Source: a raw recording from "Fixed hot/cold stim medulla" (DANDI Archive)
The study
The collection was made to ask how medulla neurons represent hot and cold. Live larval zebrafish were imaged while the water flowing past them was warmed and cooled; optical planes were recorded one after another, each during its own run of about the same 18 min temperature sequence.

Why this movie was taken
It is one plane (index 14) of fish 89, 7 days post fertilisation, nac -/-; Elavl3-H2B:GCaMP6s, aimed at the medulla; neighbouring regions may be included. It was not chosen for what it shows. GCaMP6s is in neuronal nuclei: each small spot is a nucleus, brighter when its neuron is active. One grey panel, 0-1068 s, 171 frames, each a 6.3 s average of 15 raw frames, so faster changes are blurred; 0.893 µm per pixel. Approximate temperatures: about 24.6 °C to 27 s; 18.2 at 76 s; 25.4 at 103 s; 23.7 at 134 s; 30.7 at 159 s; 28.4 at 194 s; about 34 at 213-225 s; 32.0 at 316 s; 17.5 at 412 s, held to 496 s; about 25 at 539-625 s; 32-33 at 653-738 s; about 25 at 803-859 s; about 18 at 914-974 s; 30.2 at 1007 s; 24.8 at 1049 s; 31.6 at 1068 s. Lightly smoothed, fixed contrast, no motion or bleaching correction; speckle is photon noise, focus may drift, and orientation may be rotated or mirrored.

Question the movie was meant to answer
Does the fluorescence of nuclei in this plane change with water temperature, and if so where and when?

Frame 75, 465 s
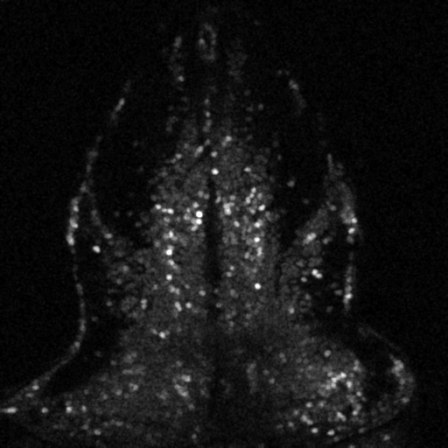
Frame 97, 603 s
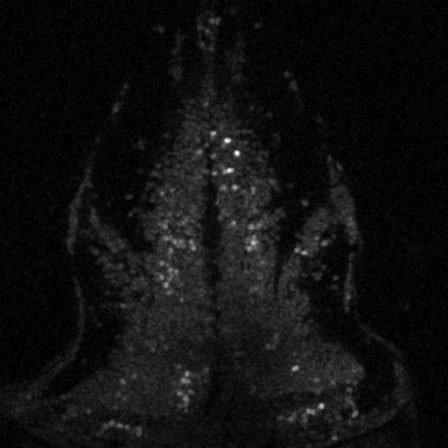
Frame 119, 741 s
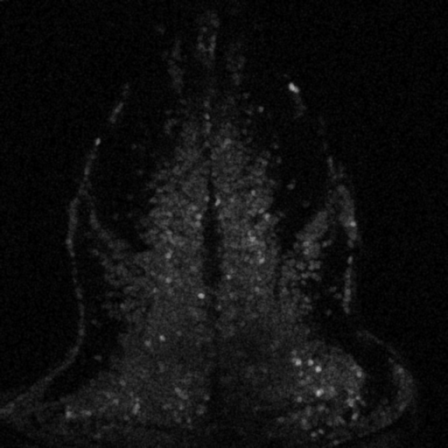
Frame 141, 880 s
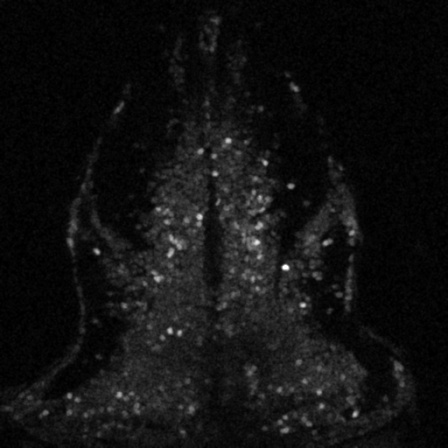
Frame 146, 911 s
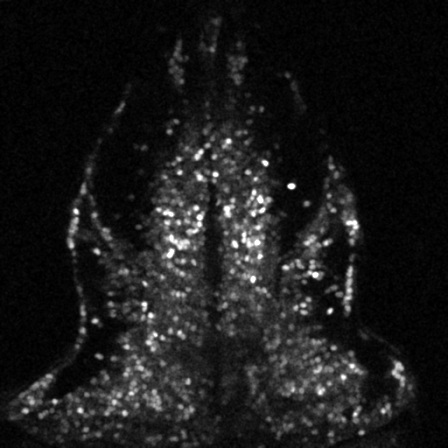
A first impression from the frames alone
The neurons that survive cold adaptation form spaced longitudinal columns, and the same positions return in both holds. Seen: at 465-484 s and again at 961-974 s, well-separated single nuclei stand in a line parallel to the midline, with a partial mirror column, while most cells around them have faded. Several positions along the line match between the holds, which are about 8 min apart. The cells dim on rewarming. Known from other work: larval hindbrain neurons are arranged in longitudinal stripes sharing transmitter type and birth order. Inference: persistence in cold may belong to one such stripe or an iterated segmental cell type, so cold level would be carried by a defined anatomical class rather than a scattered subset.

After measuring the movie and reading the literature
Slow-fading cold-active neurons gather in two hindbrain columns
In one larval zebrafish, 32 of 346 hindbrain cells stayed bright late in two separate cold periods while most others faded, and 17 of those 32 lay in a pair of mirror-image columns that hold only a quarter of all the cells.

What cannot be tested comes first: no marker, rhombomere landmark or behaviour accompanies this film, so stripe identity, segmental iteration and true temperature coding are all open. The column itself is shown in one fish only.

Most neurons in this medullary plane answer cooling with a brief surge. Held near 17.7 C, the average nucleus loses most of its response in about half a minute, but a minority stays bright. The first reader saw these as spaced longitudinal columns whose positions return in both cold holds. The columns are plain by eye, and the holds are the best-aligned parts of the film. Averaging over 6.3 s could hide bursts but could not make minute-long persistence or columns.

The repeat is strong. Of 346 central nuclei, 32 are among the top 38 late in both holds, against 17.3 for cells matched on peak and 25 C brightness (maximum 25). All five other movies, including two other fish, also beat their matched chance. The retained fraction repeats in unclipped cells too (rho 0.70).

The columns are real in this plane. 17 of the 32 repeat cells lie 29-45 um from the midline, where 87 of 346 nuclei lie. Position-, peak- and baseline-matched draws do not explain it (p 0.005 or less), and a band defined in hold one predicts persistence in hold two even without hold-one survivors (p=0.001). The adjacent plane, partly the same tissue, shows it more strongly: 19 of 24 cells. Plane 12 is weak, plane 17 lacks it, and neither other fish, imaged at other depths and fields, shows it.

Several measurements limit the reading. The cells adapt slowly rather than escaping adaptation: column survivors fall from 0.58 to 0.30 during hold one, others from 0.34 to 0.02. Fifteen of 32 repeat cells lie off the band, and 70 of 87 band nuclei are not repeat cells. Cells bright at 25 C form an equally tight column and share 18 of 38 members, so the zone may hold tonic neurons generally. Even spacing is marginal, and the stronger side does not repeat in the next plane.

The best reading is a reproducible, slowly adapting set, graded from least active when hot to most active in cold, enriched in one longitudinal zone of this fish. The nearest paper opened maps swim-locked cells to a glycinergic hindbrain stripe; columns, persistent eye-position cells and cooling-evoked calcium surges are also known. What remains is columnar enrichment of slowly adapting cold cells, a modest new case. The dataset's own paper was not found, so it may already be plotted there.

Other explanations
1. Brightness or expression only: against, matched p=0.001 and 0.005, overlap 32 vs 17.3 matched. Under 5%.
2. The column holds tonically active neurons in general, and cold-persistent cells are a graded part: for, 25 C-bright cells are as columnar (0.429), 18 of 38 shared, and bright non-survivors peak at 33-36 um. About 45%; it is compatible with the main explanation and removes cold specificity.
3. Motor, arousal or eye-movement activity in cold: cannot be tested without behaviour; column left-right residual correlation at 25 C only 0.07 (others 0.01) at 6.3 s resolution. About 20%.
4. Cold slows calcium clearance: a uniform effect is excluded because neighbours fade; a cell-specific one is not. About 10-15%.
5. Drift, focus, clipping, averaging: under 5%. The holds are the best-aligned frames and the retained fraction repeats in unclipped cells. A 6.3 s average cannot create 60 s persistence or columns, and 0.8 px smoothing is smaller than a nucleus; no projection was used. Averaging hides fast bursts, so tonic firing and repeated bursts look alike. Size of the rewarming fall may include focus shift.
6. Segmentally iterated type: spacing marginal and not repeated clearly. About 10%.

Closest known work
Nearest: PMC6134141 (passages read): zebrafish hindbrain stripes by transmitter and age (citing Kinkhabwala et al.), and a functional class, swim-locked cells, mapped to the medial-most engrailed1b glycinergic stripe. Same: function mapped to a longitudinal stripe. Differs: locomotion, markers, no temperature.
PMC4978520 (passages read): repeated hindbrain columns; escape inhibition. Differs: no temperature.
PMC6936144 (passages read): eye-position neurons in r5/6 columns, r7/8 integrator with persistent activity, a cluster 40 um lateral to the MLF. Differs: eye movement, no temperature.
PMC8996001 (passages read): gradual cooling (target 11 C) raises hindbrain calcium in larvae. Differs: colder, anaesthesia; passages read give no columns or slow-adapting subset.
Left as new: columnar enrichment of slowly adapting cold cells, in one fish.

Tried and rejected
Brightness alone (rejected). Clipping for repeat identity (rejected). Regular spacing (not established). Exclusive column class (rejected). Stable side difference (not repeated). Same column in plane 17 and two other fish (not found). Column by retention RATIO instead of amplitude: present in plane 14 (0 of 500) and 15 (p=0.010), not in 12 (p=0.39) or 17 (p=0.096). Cross-hold band test excluding hold-1 survivors: plane 15 p=0.006, plane 12 p=0.15. In the two other fish a lateral band was best at 22 and 10 um (peak-matched p=0.006 and 0.010), but the stricter test fails in one (p=0.63) and is p=0.013 in the other. Planes 14 and 15 share part of their tissue (image correlation 0.35 vs 0.02 shifted and 0.90 within plane), so are not fully independent. Bilateral co-fluctuation at 25 C: little.

